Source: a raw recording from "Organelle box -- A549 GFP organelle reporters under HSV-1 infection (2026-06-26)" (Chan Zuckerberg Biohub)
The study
Live human lung adenocarcinoma A549 cells, each well carrying one GFP-tagged organelle marker (NPM1, H2BC21, SLC3A2, ACTB, G3BP1 or CLTA), are left uninfected or given mCherry-tagged herpes simplex virus 1 (HSV-1) at MOI 3 and imaged by spinning-disk confocal.

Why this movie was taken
It is one of 32 infected-condition fields (wells B6, C6) for the CLTA marker, with 9 uninfected fields (well A6) for comparison. It was collected systematically, not chosen for an event. Four panels show one field: top left, GFP-CLTA, marking clathrin-coated vesicles (maximum projection, perhaps not the cells' whole depth); top right, label-free phase, one plane; bottom left, viral mCherry, which fills infected cells, one plane; bottom right, Hoechst (DNA), one plane. Seven frames: 0, 3, 6, 9, 12, 15 and 18 h after virus addition. Scale 0.352 µm per pixel. Fluorescence has fixed contrast and gamma 0.7; the brightest parts can saturate. Bleaching, drift and focus are uncorrected. Cells can move, divide or detach unseen between frames; fields of one well may overlap.

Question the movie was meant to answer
Do the clathrin marker, cell shape, nuclear DNA and viral mCherry signal change over 18 h after virus addition, and if so when and in which cells?

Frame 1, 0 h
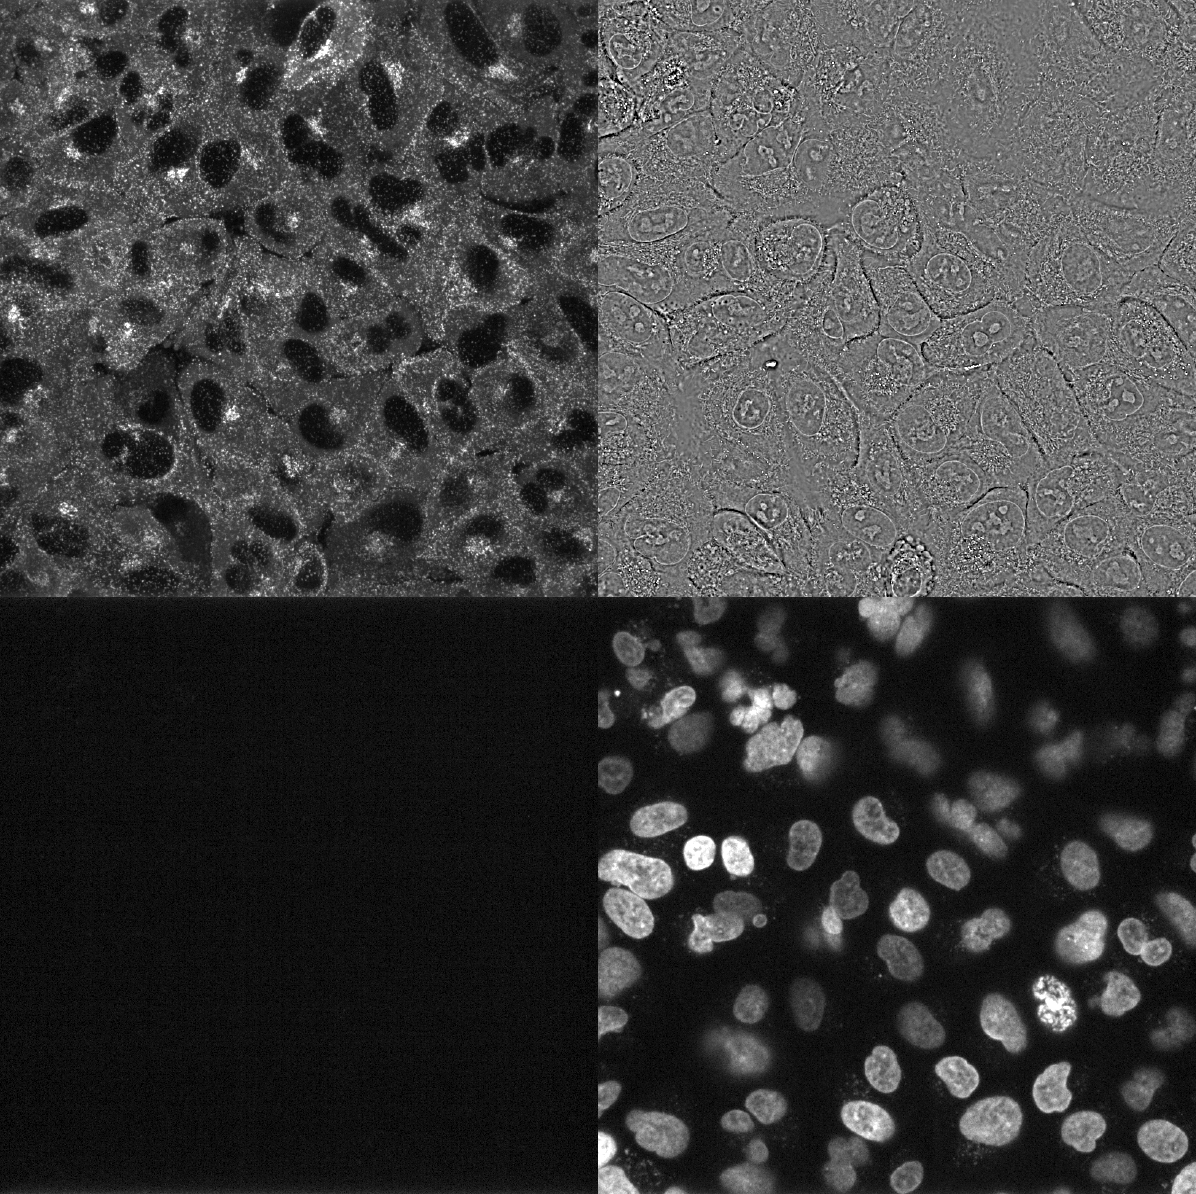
These A549 cells form a nearly confluent, flat epithelial sheet, and their clathrin traffic is at its starting state. Clathrin light chain A helps form the coats that bud vesicles from the plasma membrane during endocytosis and from the trans-Golgi network and endosomes during sorting. GFP-CLTA fits both roles: fine puncta are scattered through each cell, and brighter clusters sit beside many nuclei, probably at the Golgi and recycling endosomes. The nuclei largely exclude it.

The experiment asks what happens when HSV-1 takes over this machinery. From other work, the virus delivers its genome to the nucleus, builds replication compartments that displace host chromatin, and later reroutes membranes for envelopment and egress, often with cell rounding. At MOI 3, about 95% of cells should receive virus if infectious particles are distributed randomly.

No cell yet shows viral mCherry, as expected before viral gene expression; incoming virions would probably be too faint to register here. The cells are spread, with clear nucleoli and intact borders. Hoechst shows mostly oval nuclei with textured chromatin, but some are lobed or fragmented-looking, so irregular nuclei predate infection here. One nucleus has coarsely condensed chromatin, probably prophase, suggesting that the population is still cycling.

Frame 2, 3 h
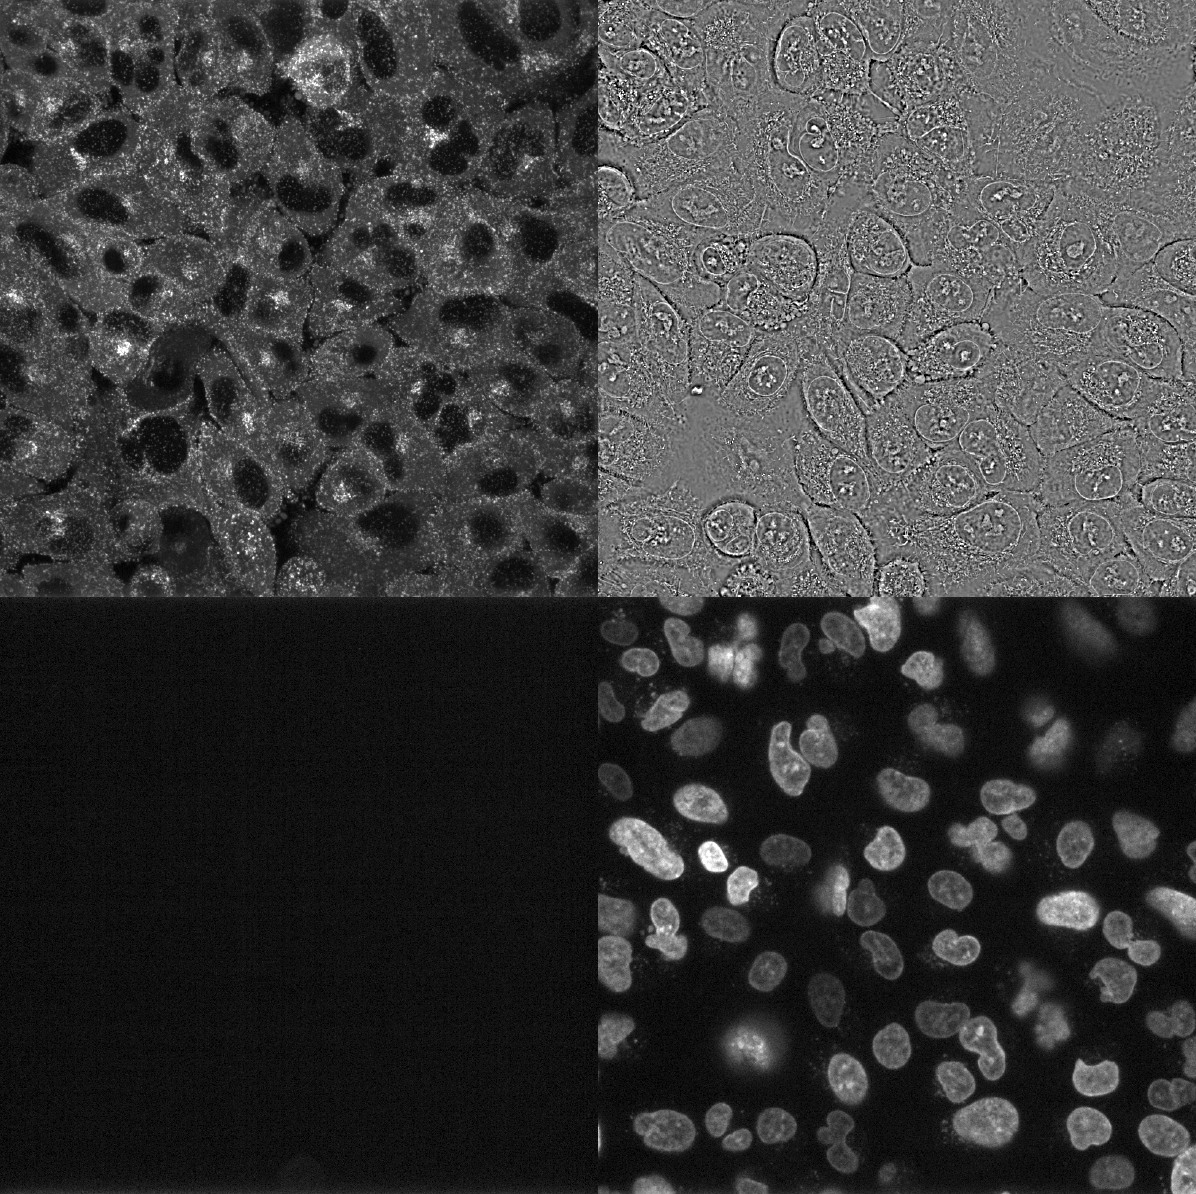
The virus is probably still in its early phase: HSV-1 immediate-early and early genes are typically active by 3 h in other work, but almost no viral mCherry is detectable here. The one exception is a faint glow filling a rounded, granular cell at the lower edge, about one and a half times the surrounding background. Nothing glowed there at 0 h, so this is probably the first reporter expression rather than background from a thick cell.

The sheet has loosened modestly. Gaps between neighbours have grown from about 1% to 3% of the field, and several cells have sharper, more rounded borders, suggesting partial retraction. Uninfected sheets, which began sparser, were closing their gaps over the same hours, so loosening fits early infection better than a general culture effect. Clathrin puncta persist, and juxtanuclear clusters remain about as numerous as before, so the Golgi and endosomal coats are not yet visibly reorganised.

Nucleoli remain visible and nuclei are not obviously swollen. Some have sharper chromatin rims, but focus has also improved, so margination is unproven. Two irregular nuclei now lie where the condensed one was, probably daughters of an unseen division.

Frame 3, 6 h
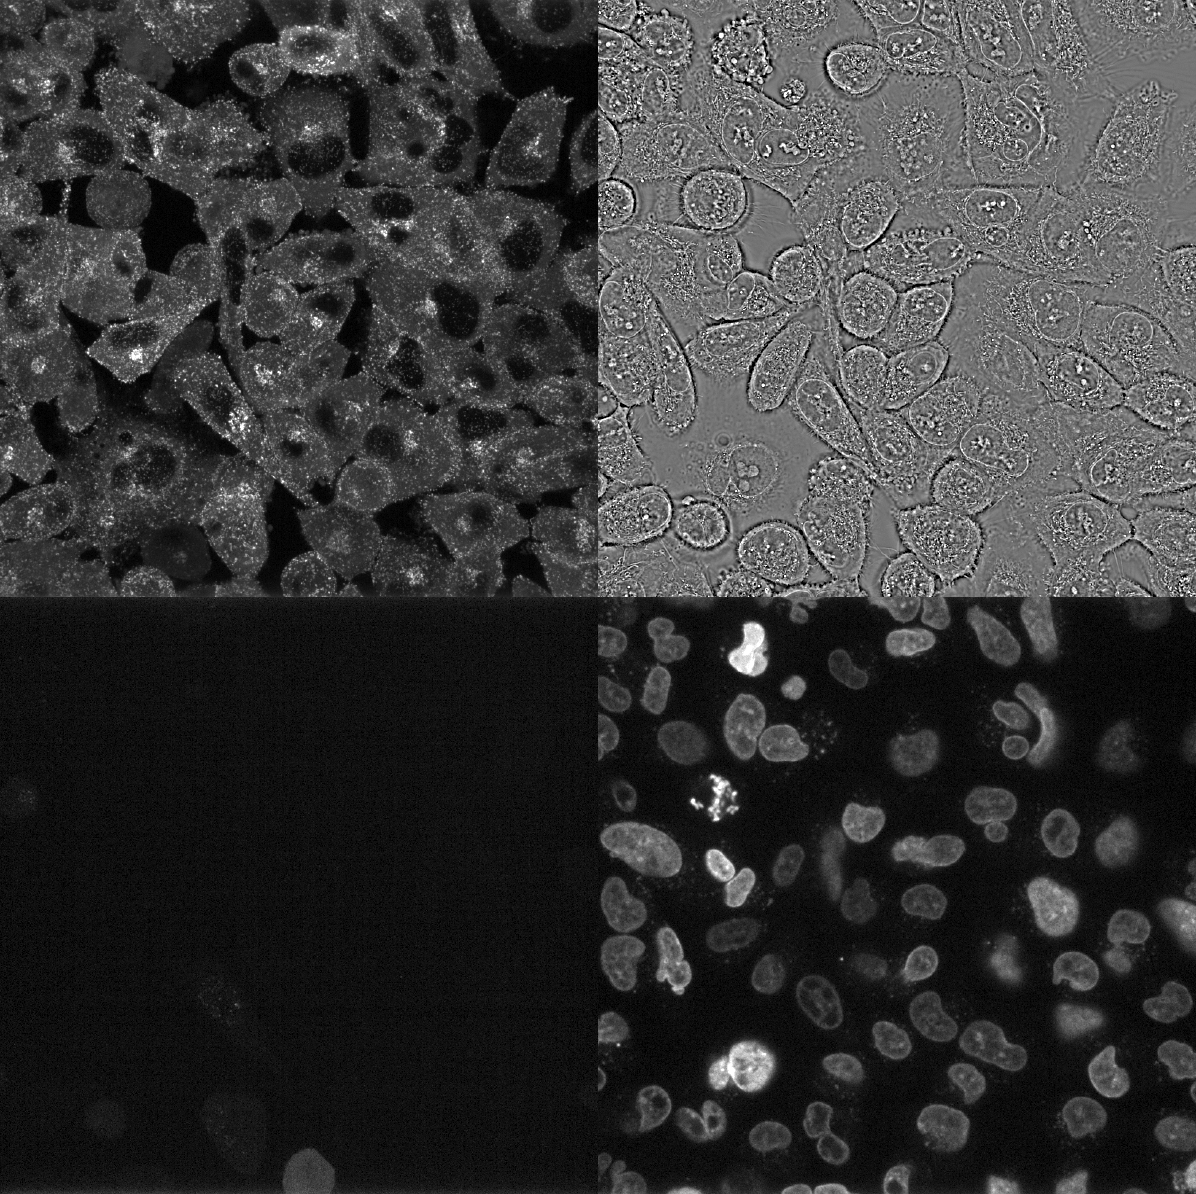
Viral gene expression is now detectable in a few cells. The rounded cell at the lower edge has become clearly mCherry-positive, with about nine times its 3 h signal over background. A few others, including a small rounded cell and an elongated one nearby, are barely above background. In several of these faint cells the first mCherry appears as fine puncta over the nucleus, suggesting that some of the tagged product gathers there from the start.

The sheet has retracted much more widely: flat neighbours have pulled apart into spindle-shaped or rounded cells, and gaps now take up about 14% of the field. Most of these cells lack visible mCherry, yet uninfected sheets became more confluent over the same interval. Infection therefore probably weakens adhesion and the cytoskeleton before the reporter accumulates. Clathrin puncta and many juxtanuclear clusters persist, so its coats are not broadly lost.

One rounded cell with scattered condensed chromosomes is probably in prometaphase, and its clathrin looks more diffuse; its rounding is therefore mitotic. A few interphase nuclei show chromatin rims around dark interior patches, possibly early replication compartments, but nucleoli could look similar. A shrunken, granular cell with dense chromatin is probably dying.

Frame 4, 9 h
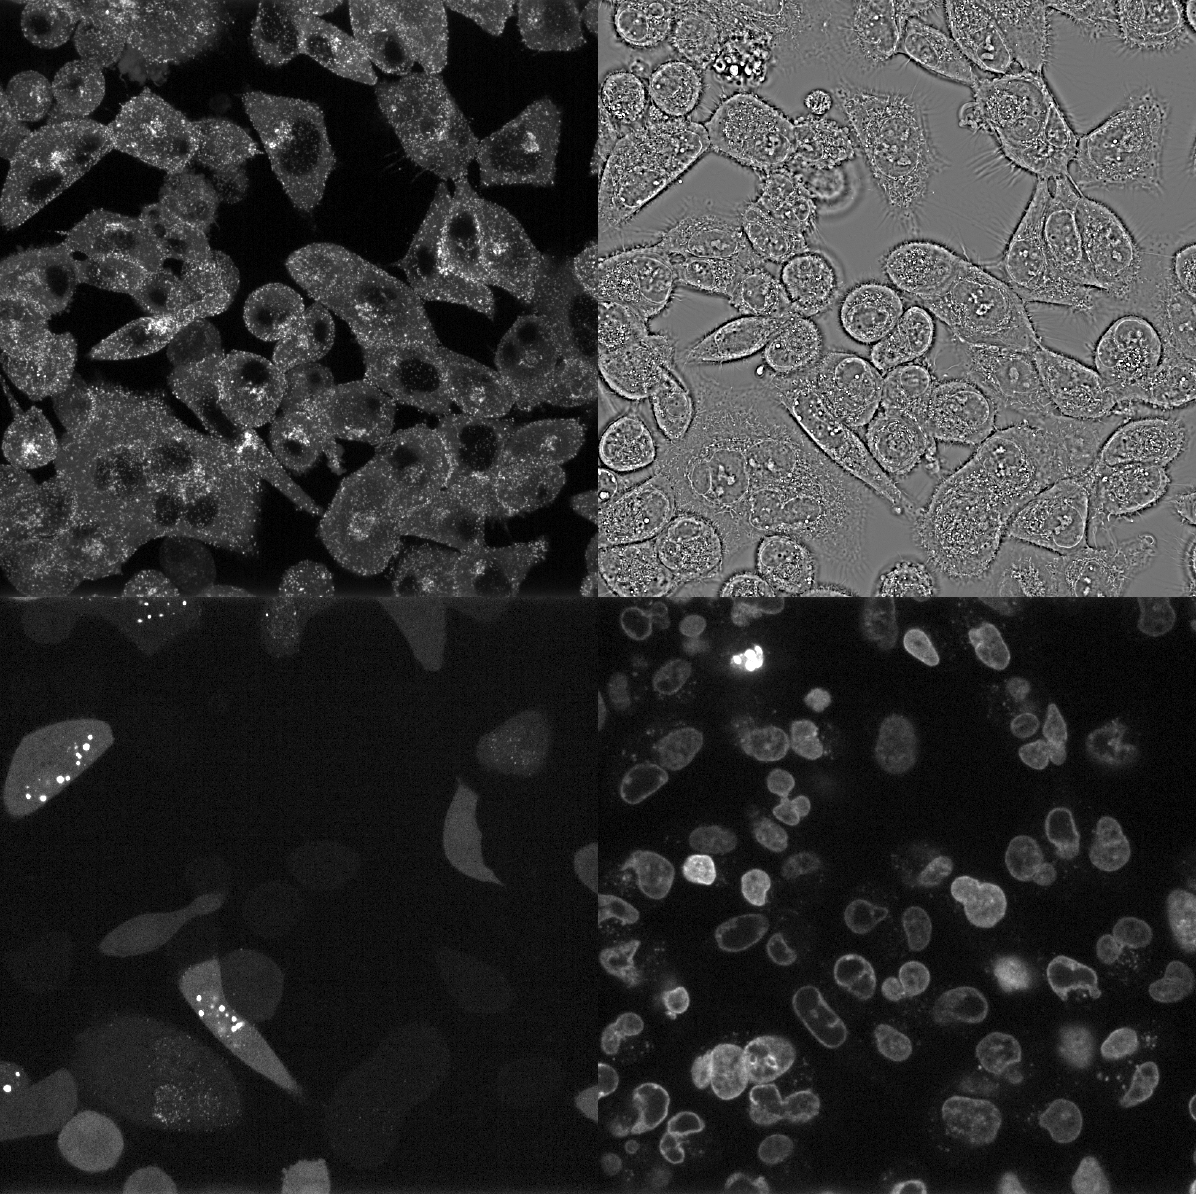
Infection has become plainly visible but remains asynchronous. mCherry has spread from a few cells to a large minority, from barely detectable to strong, probably reflecting differences in entry time, genome dose or cell state. Several positive cells hold bright mCherry spots, and most of these lie over nuclei, including the rimmed nuclei of two bright cells. They could be nuclear assemblies or aggregates of the tagged product; in other work, some fluorescent tags on the small capsid protein VP26 aggregate in the nucleus (PMC3432071), but the tagged protein here is unknown.

More nuclei now have a bright Hoechst rim around a dark interior, which strengthens the case for replication compartments pushing host chromatin outward, although some of these cells show little mCherry. Retraction has also advanced, doubling the gaps to about 29% of the field: the cells form islands of round and spindle-shaped cells, and fine fibres at some edges probably mark former attachments.

Clathrin puncta persist, and a spindle-shaped mCherry-positive cell keeps its juxtanuclear cluster, so reporter expression does not require coat loss. A broad, flat area near the lower edge contains several nuclei within one faint, continuous mCherry signal, probably from cell fusion, although earlier multinucleation is possible. The dying cell's chromatin has condensed into compact fragments.

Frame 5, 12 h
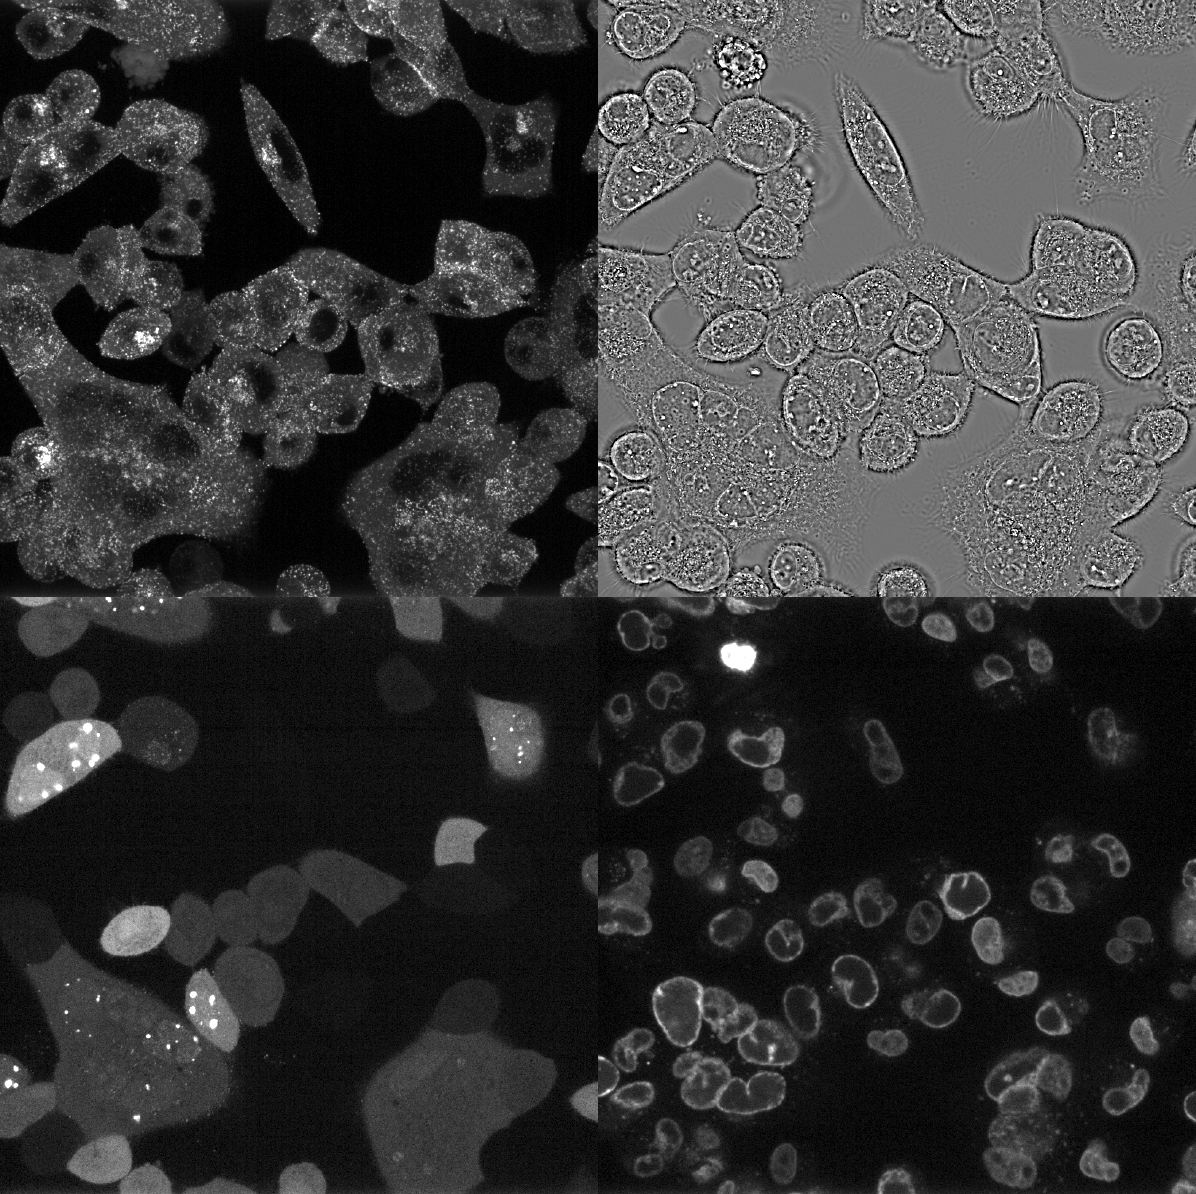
Cell fusion now looks likely alongside rising viral expression. The broad multinucleated area noted at 9 h has extended, and a second has formed where separate cell outlines stood at the opposite lower side. Each holds clustered nuclei within nearly uniform mCherry, as expected if cytoplasm is shared. This favours fusion over simple overlap, probably driven by viral glycoproteins at the cell surface. Sharp mCherry steps at some adjoining cells mark neighbours that have not mixed.

Roughly half the cells are now mCherry-positive, and early expressers are brighter. Two positive spindle-shaped cells have contracted into compact ovals, but a mCherry-negative cell also narrowed from broad to spindle-shaped, so shape change still does not track the reporter alone. Gaps now occupy about 37% of the field.

Many more nuclei, including large ones in the fused areas, have thin Hoechst rims around dark interiors, consistent with expanding replication compartments. Clathrin puncta persist. In the fused areas they extend through the shared cytoplasm but are already concentrated among the nuclei, most clearly in the second area, whereas a strongly mCherry-positive oval cell keeps one bright cluster. Fusion may therefore pool Golgi and endosomal membranes near the nuclei without dismantling clathrin coats.

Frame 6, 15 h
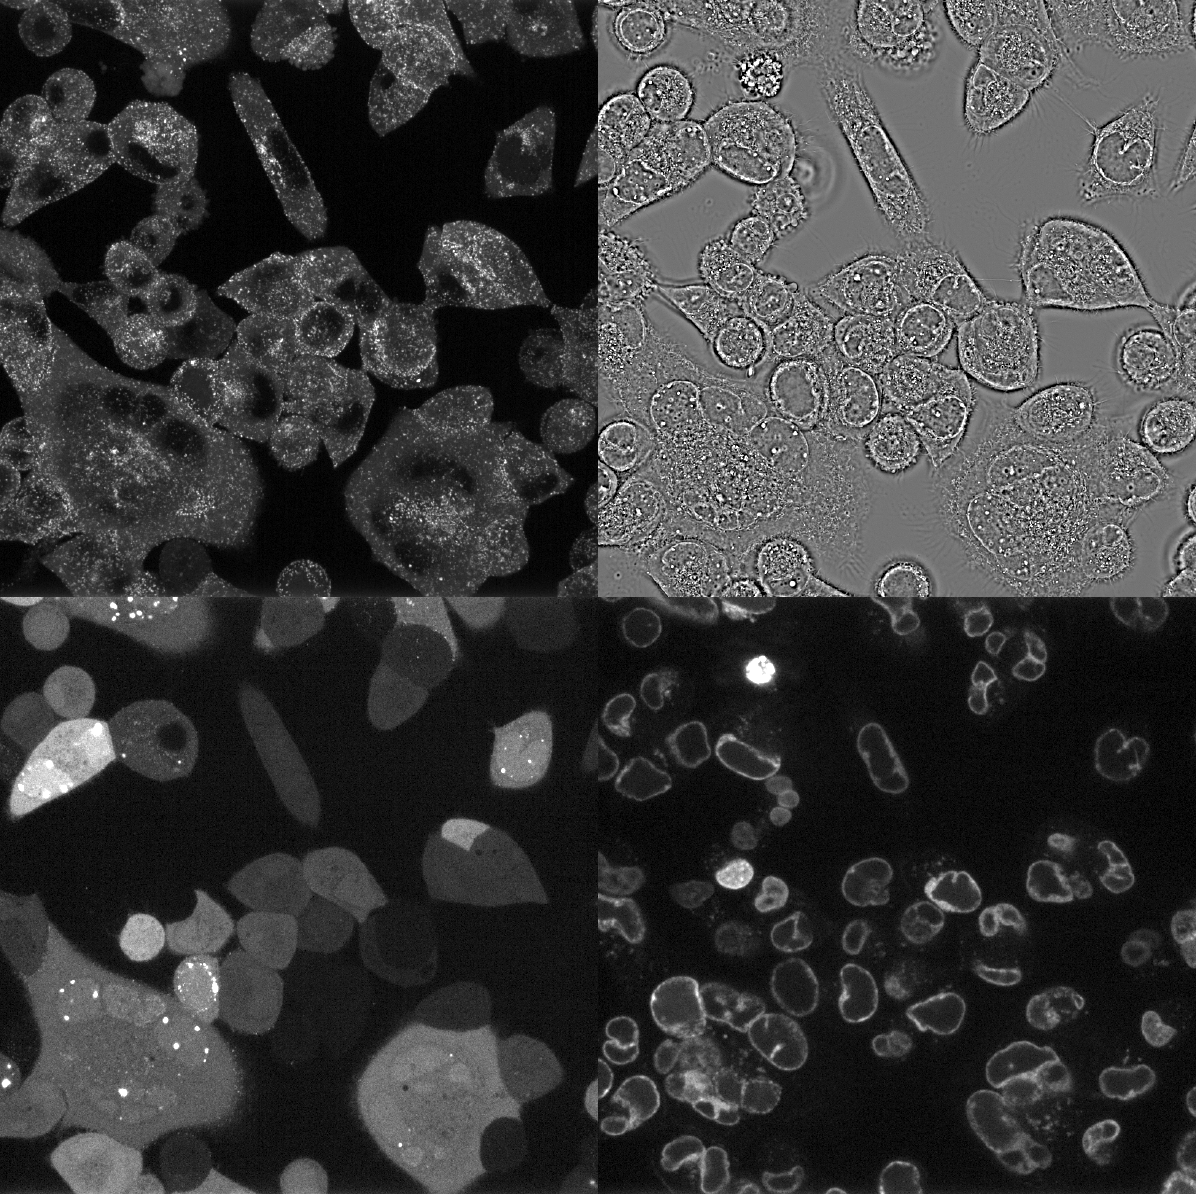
Infection is progressing in previously quiet cells while early expressers enter later stages. The isolated spindle-shaped cell links these steps: it becomes mCherry-positive as its nucleus enlarges, from about 250 to 350 µm² in section, and its chromatin forms a clear rim, as expected if replication compartments fill the interior. Similar rims now mark most nuclei.

Both large syncytia gain mCherry, and several of their nuclei stand out above the cytoplasm. In the left one, rimmed nuclei already ring a granular centre containing clathrin puncta. Many bright mCherry spots still overlie nuclei here and in other cells, so nuclear viral assemblies remain a possibility. In one small cell, a few large spots have given way to many small ones near the nuclear edge.

Cells can touch closely without mixing. A tightly packed group at the right looks like one smooth body beside a brighter neighbour, but its two parts differ slightly in mCherry, as they did at 12 h, so they have probably not fused. Nearby, a faintly positive cell forms a crescent around a dimmer one, possibly a cell-in-cell arrangement.

Clathrin puncta persist, but the strongly positive oval cell has rounded up and lost its bright cluster, suggesting late Golgi or endosomal dispersal rather than general coat loss.

